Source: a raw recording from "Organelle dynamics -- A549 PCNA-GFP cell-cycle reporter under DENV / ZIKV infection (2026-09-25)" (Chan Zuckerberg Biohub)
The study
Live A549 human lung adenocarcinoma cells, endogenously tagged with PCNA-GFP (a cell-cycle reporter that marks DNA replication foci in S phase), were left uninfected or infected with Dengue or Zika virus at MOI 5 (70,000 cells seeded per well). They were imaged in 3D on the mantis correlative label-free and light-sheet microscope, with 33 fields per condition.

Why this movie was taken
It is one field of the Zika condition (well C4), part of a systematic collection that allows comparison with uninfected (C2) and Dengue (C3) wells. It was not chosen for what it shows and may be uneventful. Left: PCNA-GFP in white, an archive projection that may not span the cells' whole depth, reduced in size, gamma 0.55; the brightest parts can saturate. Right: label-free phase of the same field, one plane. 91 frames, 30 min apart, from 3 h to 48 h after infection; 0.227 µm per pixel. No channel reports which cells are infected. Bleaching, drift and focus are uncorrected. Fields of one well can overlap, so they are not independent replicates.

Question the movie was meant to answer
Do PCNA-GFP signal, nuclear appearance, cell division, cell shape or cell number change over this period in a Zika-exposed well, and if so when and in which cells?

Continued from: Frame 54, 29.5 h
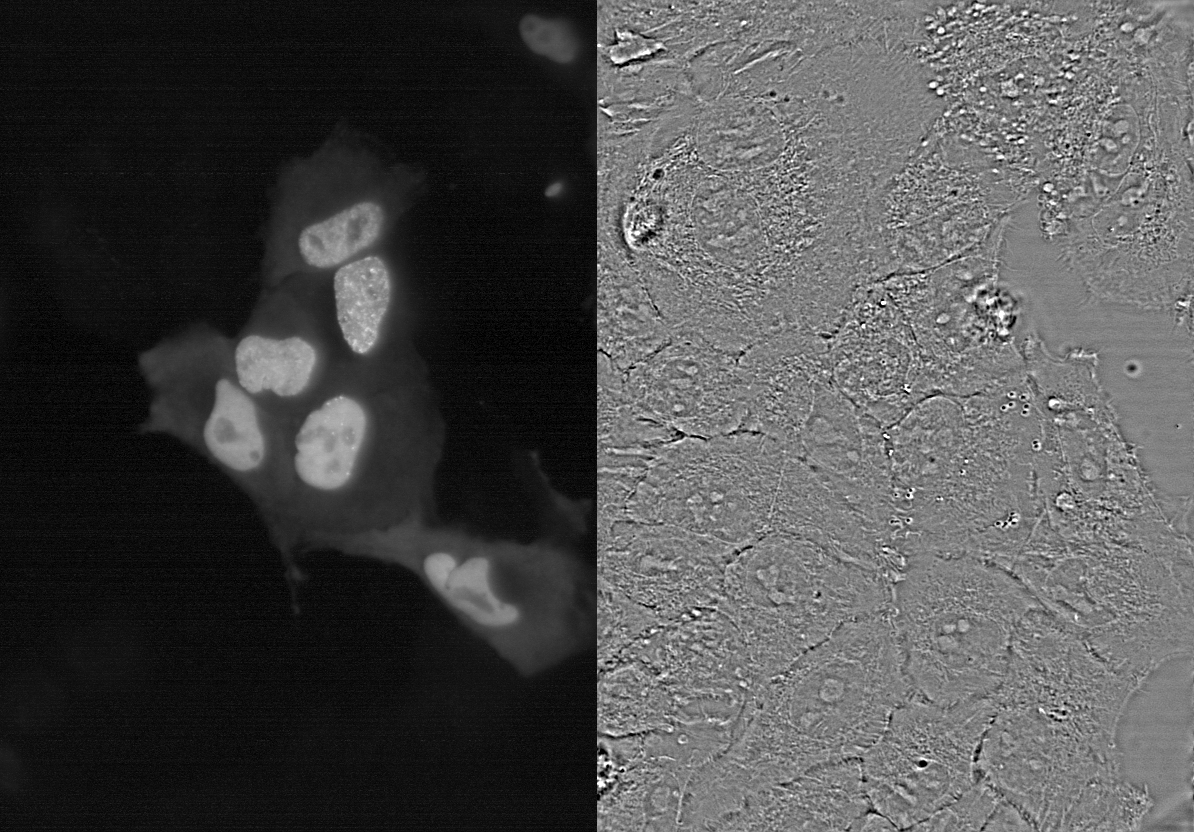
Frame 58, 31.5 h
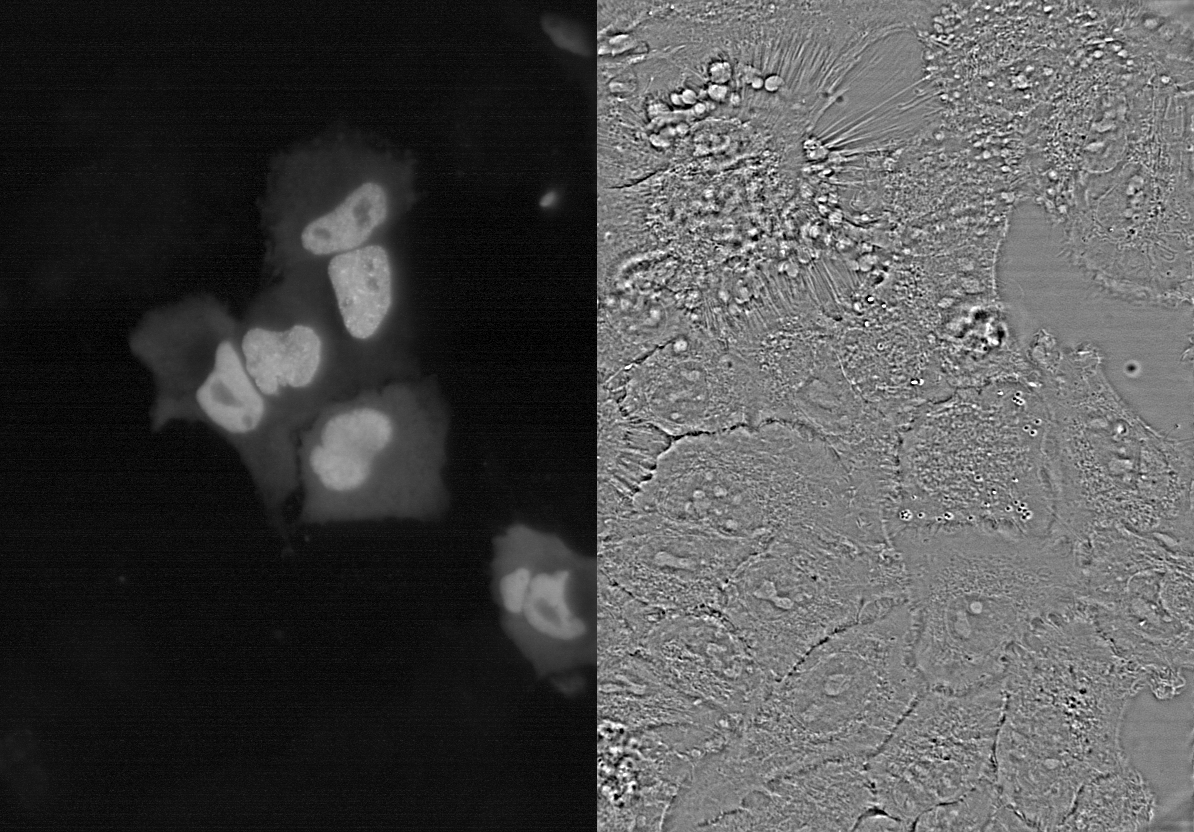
The central nucleus moves from a short G2 into mitosis. Its last foci are gone by 30 h, and the nucleus stays smooth with dark nucleoli until 31 h. At 31.5 h the nucleoli have vanished, the nuclear edge is blurred and PCNA rises in the contracting cytoplasm, as expected when nucleoli disassemble and the envelope becomes permeable. Its roughly 2 h G2 shows that its long S phase did not prevent mitotic entry.

The notched sister stays almost as smooth as a G2 nucleus and undivided, its clefts deepening. In the upper pair, foci lose contrast in both nuclei between 29.5 and 31.5 h, without first coarsening into late-S clumps. This could be replication winding down or clamps partly unloading; neither nucleus rounds up. The lower pair still shows no foci 18 h after division, consistent with long G1 or quiescence. Its gap-side cell withdraws its process and separates from the cluster by 31 h, its lobed nucleus still curved around the PCNA-poor zone.

A large, flat, PCNA-poor cell abruptly contracts between 31 and 31.5 h, leaving radiating retraction fibres and swollen blebs. This is probably cell death, apoptotic or lytic; Zika is a possible cause but cannot be assigned.

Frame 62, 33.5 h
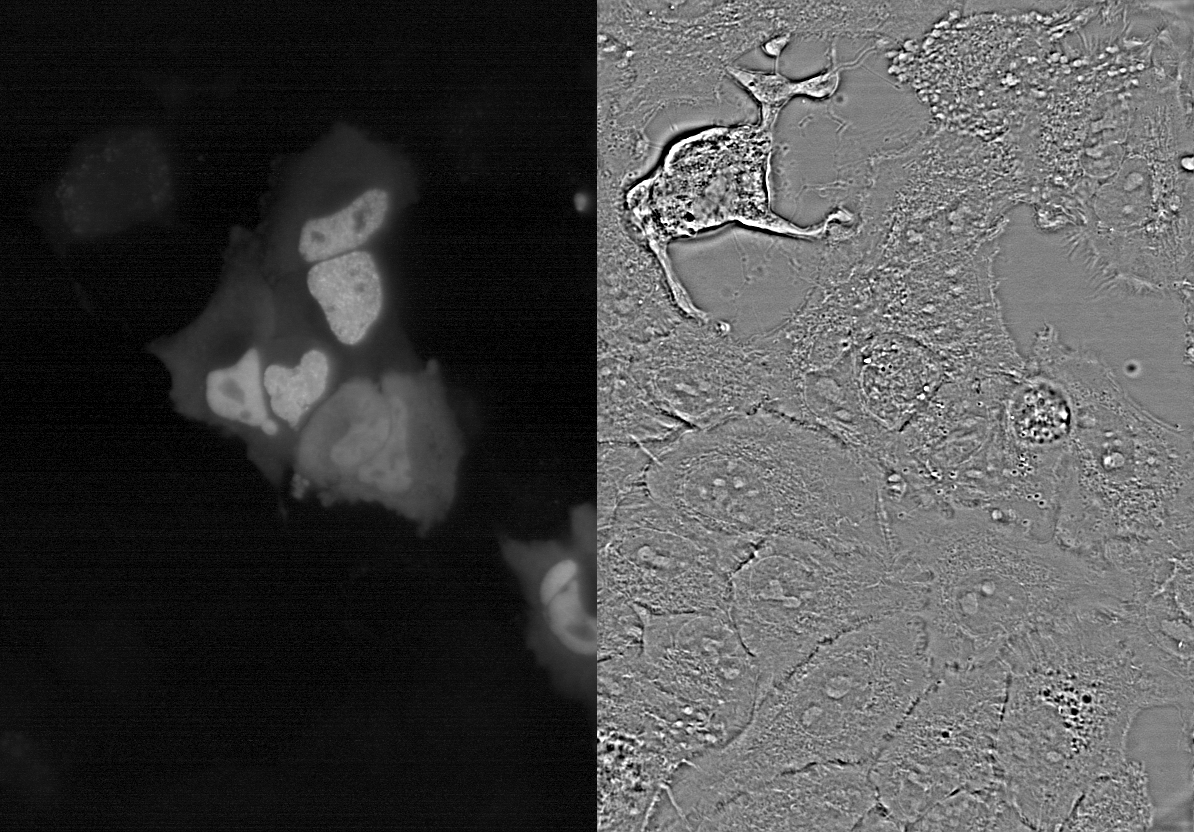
The central cell completes division rapidly. Its envelope was failing at 31.5 h, and by 32 h it has become two rounded, blebbing daughters with dispersed PCNA, so its long S phase did not block cytokinesis; the chromosomes themselves are not visible. By 32.5 h the daughters respread side by side. Their nuclei rise only modestly above the cytoplasm by 33.5 h, probably as re-formed envelopes import PCNA in early G1, and are pressed into irregular shapes along their shared border.

The notched sister remains nearly smooth and undivided. The lower upper-pair nucleus still shows speckles, but its bright foci have faded further, and its dark nucleoli remain. The lower pair shows no foci; its sheet-side nucleus puts out a small stalked bud at 33.5 h, too recent to interpret.

The collapsing PCNA-poor cell blebs vigorously until 32.5 h, then becomes a smooth, shrunken body on thin tethers, nearly static by 33.5 h. This strengthens death, probably apoptotic, over mitotic rounding. Its faint signal could be autofluorescence or thicker cytoplasm. The trigger, viral or otherwise, remains unknown.

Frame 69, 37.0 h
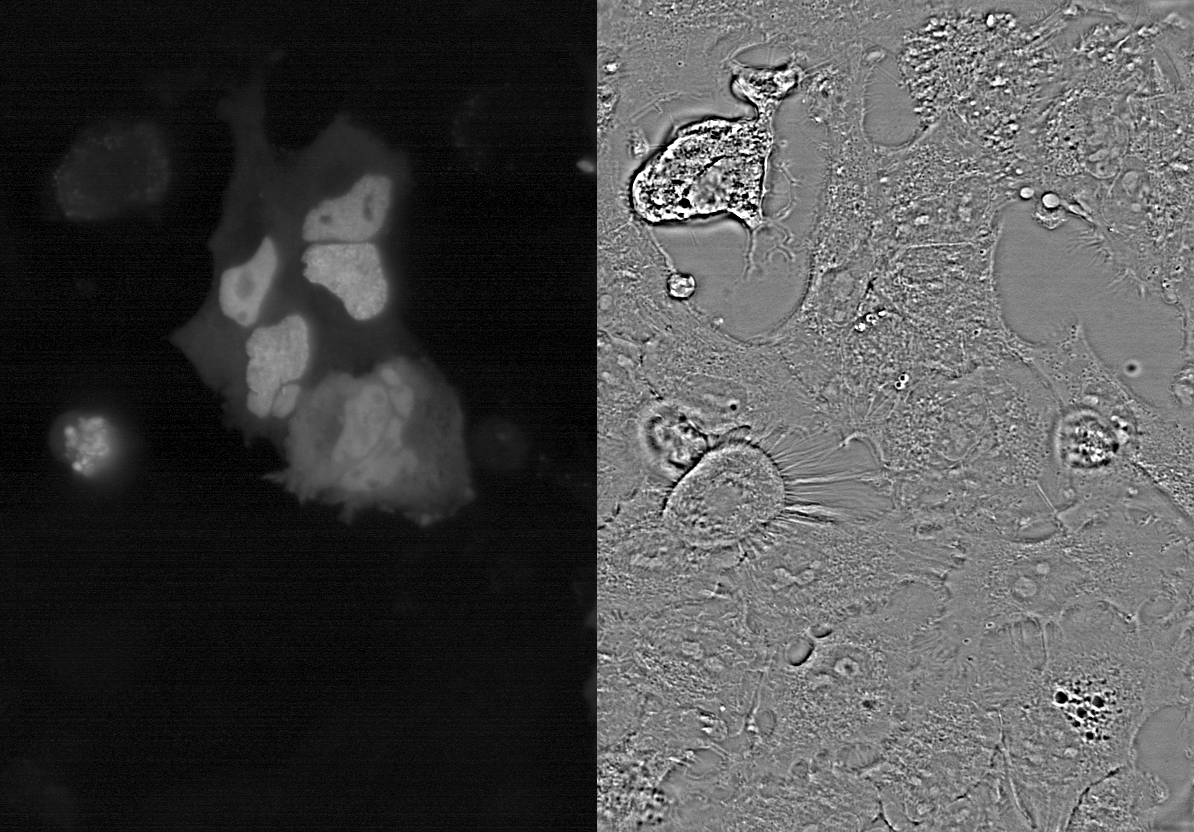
The latest division yields daughters slow to recover. Five hours after cytokinesis, their nuclei barely exceed the cytoplasm in PCNA and remain lobed, with a separate-looking piece from about 36 h. Weak import, leaky envelopes or missegregation could explain this, though overlapping cells reduce contrast.

The notched sister stays undivided, and small, smoother lobes herniate or pinch from its lower end from 34 h, reaching two by 36 h. The bud on its lower-pair neighbour shrinks at 34 h and is gone by 34.5 h, so it was a transient protrusion of that nucleus. That neighbour extends a thin process toward the gap by 37 h, while the gap-side cell leaves view. In the upper pair, one nucleus is now smooth. The other has lost its bright foci and keeps only a weak, fine speckle, 17 h after entering S, without a coarse late stage or division; it too may have left S or stalled.

Between 36.5 and 37 h a large PCNA-poor cell contracts, trailing retraction fibres, consistent with mitosis or early death. Beside it appears a refractile body with bright, clumped signal, probably a dying cell or settled corpse. The earlier dead cell shrinks further. No cause, including Zika, can be assigned.

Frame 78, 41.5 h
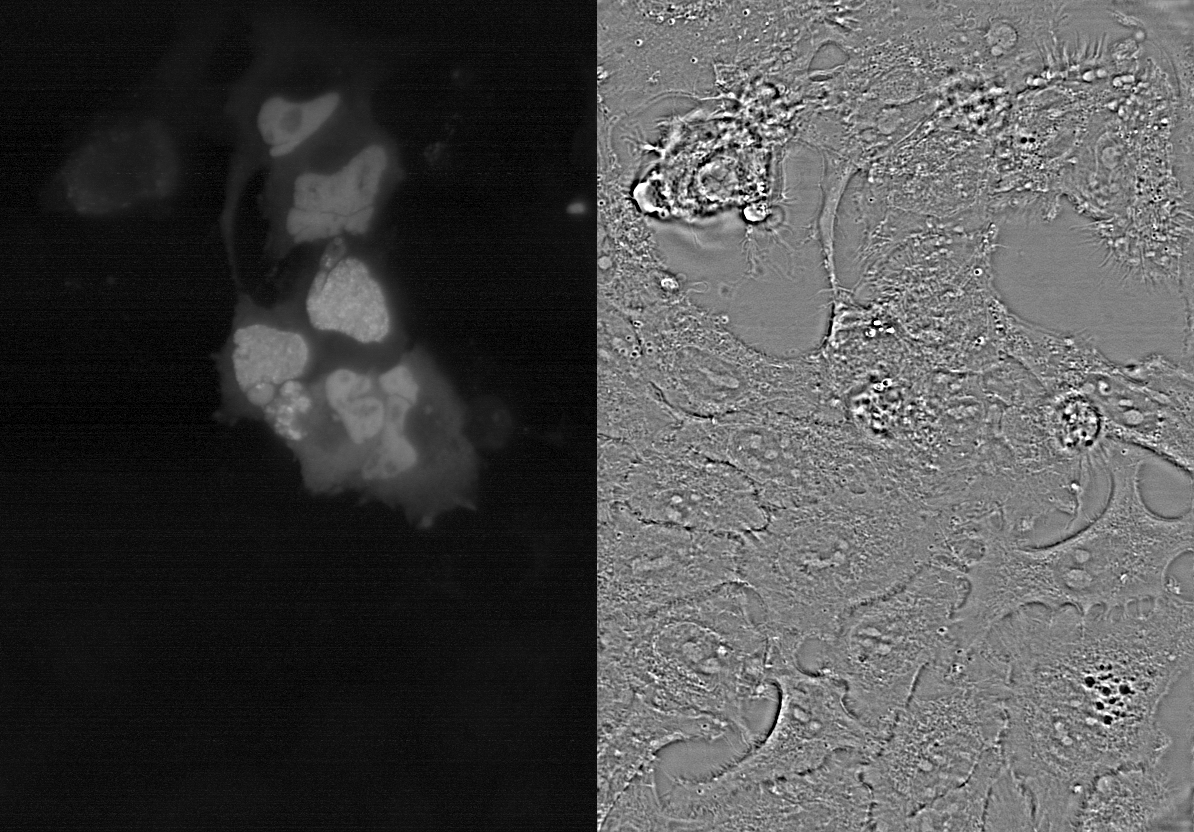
The latest daughters slowly rebuild their nuclei. Nuclear PCNA stands clearly above the cytoplasm by 40-41.5 h, about 9 h after division, so import has recovered and leaky envelopes are less likely. The nuclei still lie in several lobes or pieces, which favours missegregation or incomplete separation. The notched sister stays faintly mottled and undivided, with small lobes at its lower end. The lower upper-pair nucleus keeps only a fine speckle and loses its dark nucleoli, and gains a frayed, irregular fringe from 40 h, possibly a herniation. Its sister is smooth, creased and undivided. The lower-pair cell migrates past the upper pair toward the sheet's far edge, trailing a thin tail, still without foci 28 h after division.

The bright refractile body travels to the notched sister by 38 h, so it was a loose corpse. By 41.5 h it is flatter and granular against these cells, perhaps being engulfed. The contracted cell has respread by 37.5 h, favouring mitosis over death. Elsewhere a vesicle-rich, PCNA-poor cell contracts and blebs at 38.5 h, rounds by 40 h and shrinks to granular material by 41.5 h, probably dying; the cause is unknown.

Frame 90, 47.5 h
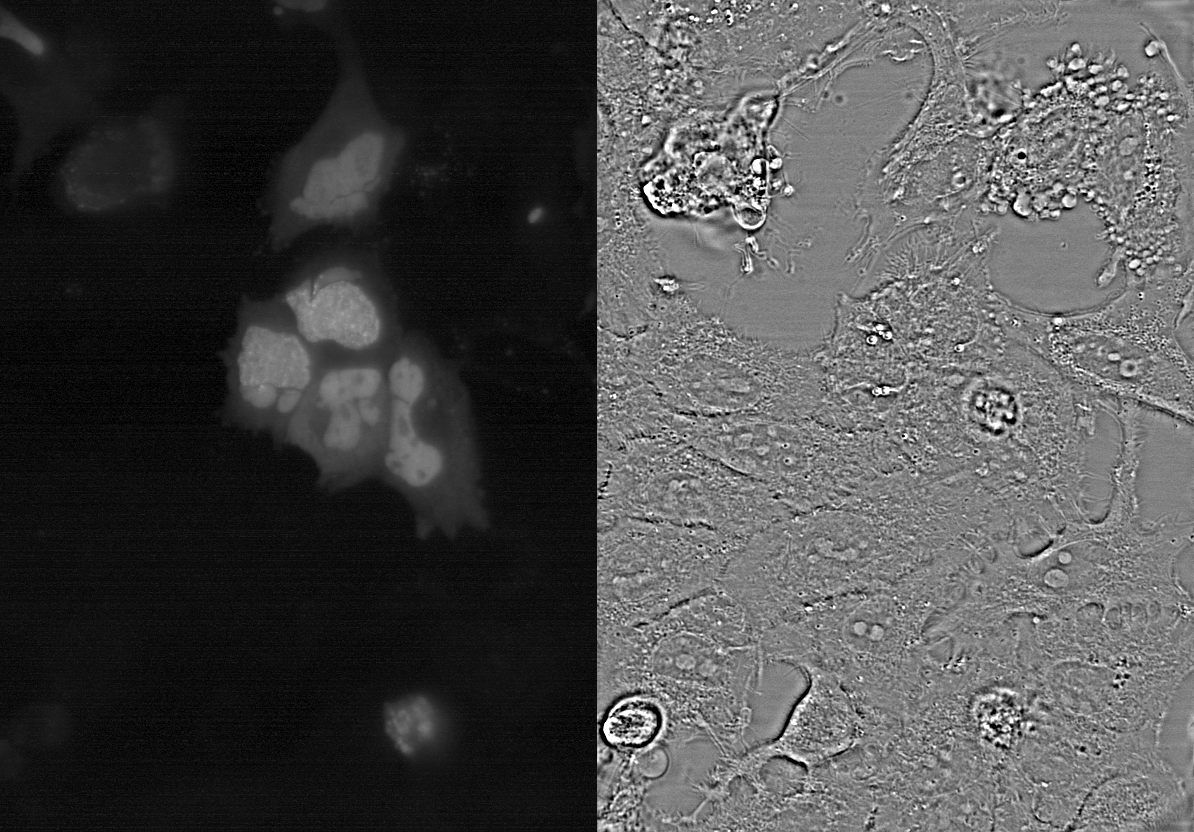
The deformed nuclei persist without resolving, while division continues elsewhere. The latest daughters have readable nuclei but no foci about 15.5 h after cytokinesis: one is a dumbbell with a narrow neck, the other a cluster of lobes, consistent with missegregation followed by long G1 or arrest. The lower upper-pair nucleus keeps a weak speckle 27.5 h after entering S, much fainter than its early foci, so slow synthesis and arrest after S both fit. Its fringe recedes by 43.5 h, then a new lobe and dim cap appear. The notched sister remains undivided. The lower-pair cell migrates out of view, its nucleus gaining a side lobe and dimming from 43 h. Another PCNA-expressing cell enters from the same edge at 43.5 h; a nuclear fragment joined by a thin strand at 44-45 h suggests a pinched nucleus.

A PCNA-poor cell rounds at 42.5 h, cleaves at 43.5 h and respreads by 44.5 h. The granular corpse slides onto the new PCNA daughters by 42.5 h and is gone at 44 h, when a similar body appears beside the newly divided PCNA-poor cells, so it may have drifted. PCNA-poor cells beside the right-hand gap gain swollen blebs while staying spread, from injury or reversible blebbing. A cell at the lower edge blebs at 45.5 h and becomes a compact refractile sphere beside a swollen bleb, uncleaved by 47.5 h, so death is likelier than mitosis.

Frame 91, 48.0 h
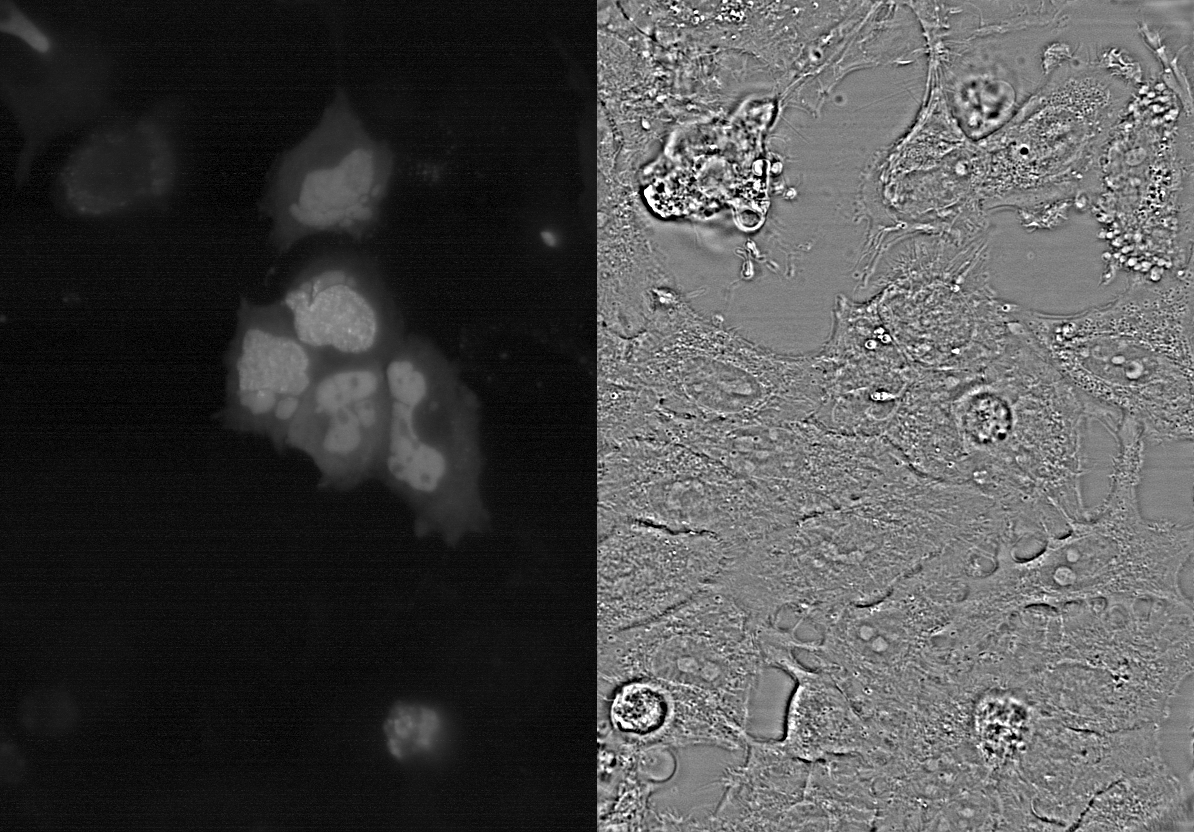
The PCNA-expressing nuclei end the movie without resolving their abnormal states. The lower upper-pair nucleus keeps a weak fine speckle and a torn-looking fringe 28 h after entering S, so it has either replicated extremely slowly or stopped without dividing. The notched sister stays faintly mottled, with small lobes beneath it, 25.5 h after losing its bright foci. The latest daughters remain lobed, with dark nucleoli and no foci, and the dumbbell nucleus curves around a PCNA-poor zone that could be packed organelles, a vacuole or a viral ER factory. The remaining upper sister, smooth and undivided, withdraws most of the long process it had stretched toward the departing lower-pair cell, as a cell does when adhesions at one end release, and small lobes line its nucleus.

One heavily blebbed cell beside the right-hand gap loses most of its swollen blebs and shows a broad, ruffled edge, so its blebbing was largely reversible, while its neighbour stays blebbed. The refractile sphere at the lower edge remains round and uncleaved, favouring death.

Overall, early divisions give way to nuclei that leave their bright S-phase pattern without dividing, misshapen nuclei and scattered deaths, but without infection labels Zika cannot be assigned as the cause.

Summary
PCNA clamps load onto DNA as foci in S phase, unload in G2, disperse through the cell at mitosis and are re-imported into daughter nuclei. From 3 to 13 h the PCNA-expressing A549 cells ran this cycle normally: foci coarsened and vanished, G2 lasted about 1-2 h, and four cells divided (about 6, 11, 12.5 and 13 h). How long that first S phase lasted is unknown, because all four were already replicating at or near the start.

In the next generation, sisters entered S up to 6 h apart. Of four daughters followed into S, only one ended it normally: after 13-13.5 h its foci coarsened, cleared, and it divided at 32 h, giving lobed daughters that had not entered S by 48 h. In the other three, bright foci disappeared without a coarse late stage (abruptly at 22-22.5 h in the notched sister, gradually over about 29-37 h in the upper pair), and none divided by 48 h.

PCNA-poor cells kept dividing until at least 43.5 h. Several others probably died, at 23.5-25, 31-33.5, 38.5-41.5 and from 45.5 h, and the sheet opened new gaps. The first corpse stayed on the sheet as a compact body.

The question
Partly. Within this field, PCNA patterns, nuclear appearance, division and cell shape all change. Normal cycling is clear at 3-16 h. Nuclear notching and lobing appear from 13-16 h, soon after the first divisions, and are conspicuous at 37 and 48 h; loss of foci without division begins at 22.5 h. These changes are seen in the few PCNA-expressing relatives. Deaths and blebbing affect PCNA-poor cells from 23.5 h.

Cell number was not counted; divisions, deaths and migration across the field edge all alter it. PCNA brightness is hard to compare because of bleaching, focus and saturation. In an uninfected field of the same experiment two nuclei also stayed in S for 13-13.5 h, but both then divided within about 1.5-3 h; lobed nuclei occur in uninfected fields too. With no infection label and so few cells, the movie cannot say whether Zika, light exposure, crowding or cell-line variation caused the changes.

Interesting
1. Three of four second-generation nuclei lost bright PCNA foci without a late-S pattern and stayed undivided for 11-25 h. This could be arrest in late S or G2 from replication stress or DNA damage, caused by infection or repeated illumination. I am confident of the failure to divide, though the cells are related, and less sure which phase they are in, because a weak speckle persists in two. EdU pulses with cyclin B1, γH2AX and p21 staining, in infected and mock wells at several light doses, would distinguish slow S from G2 arrest.

2. The one cell that did divide, after a 13 h S phase, gave daughters with multilobed nuclei and no later S phase. Its S length matches uninfected cells, so slow replication alone need not explain this; missegregation may. The sequence is clear; the cause is a guess. Chromatin and lamin imaging, with 53BP1 and p21 staining, would test it.

3. Rounded PCNA-poor zones lie against indented nuclei, for example at 29.5 and 48 h. At 29.5 h the zone is granular in phase, which suits packed organelles or a viral ER factory better than a vacuole. Zika does concentrate ER beside the nucleus in other cells (PMC10754076). I am confident of the indentation, not its origin. Staining the same cells for double-stranded RNA, Zika NS3 and ER markers would decide.

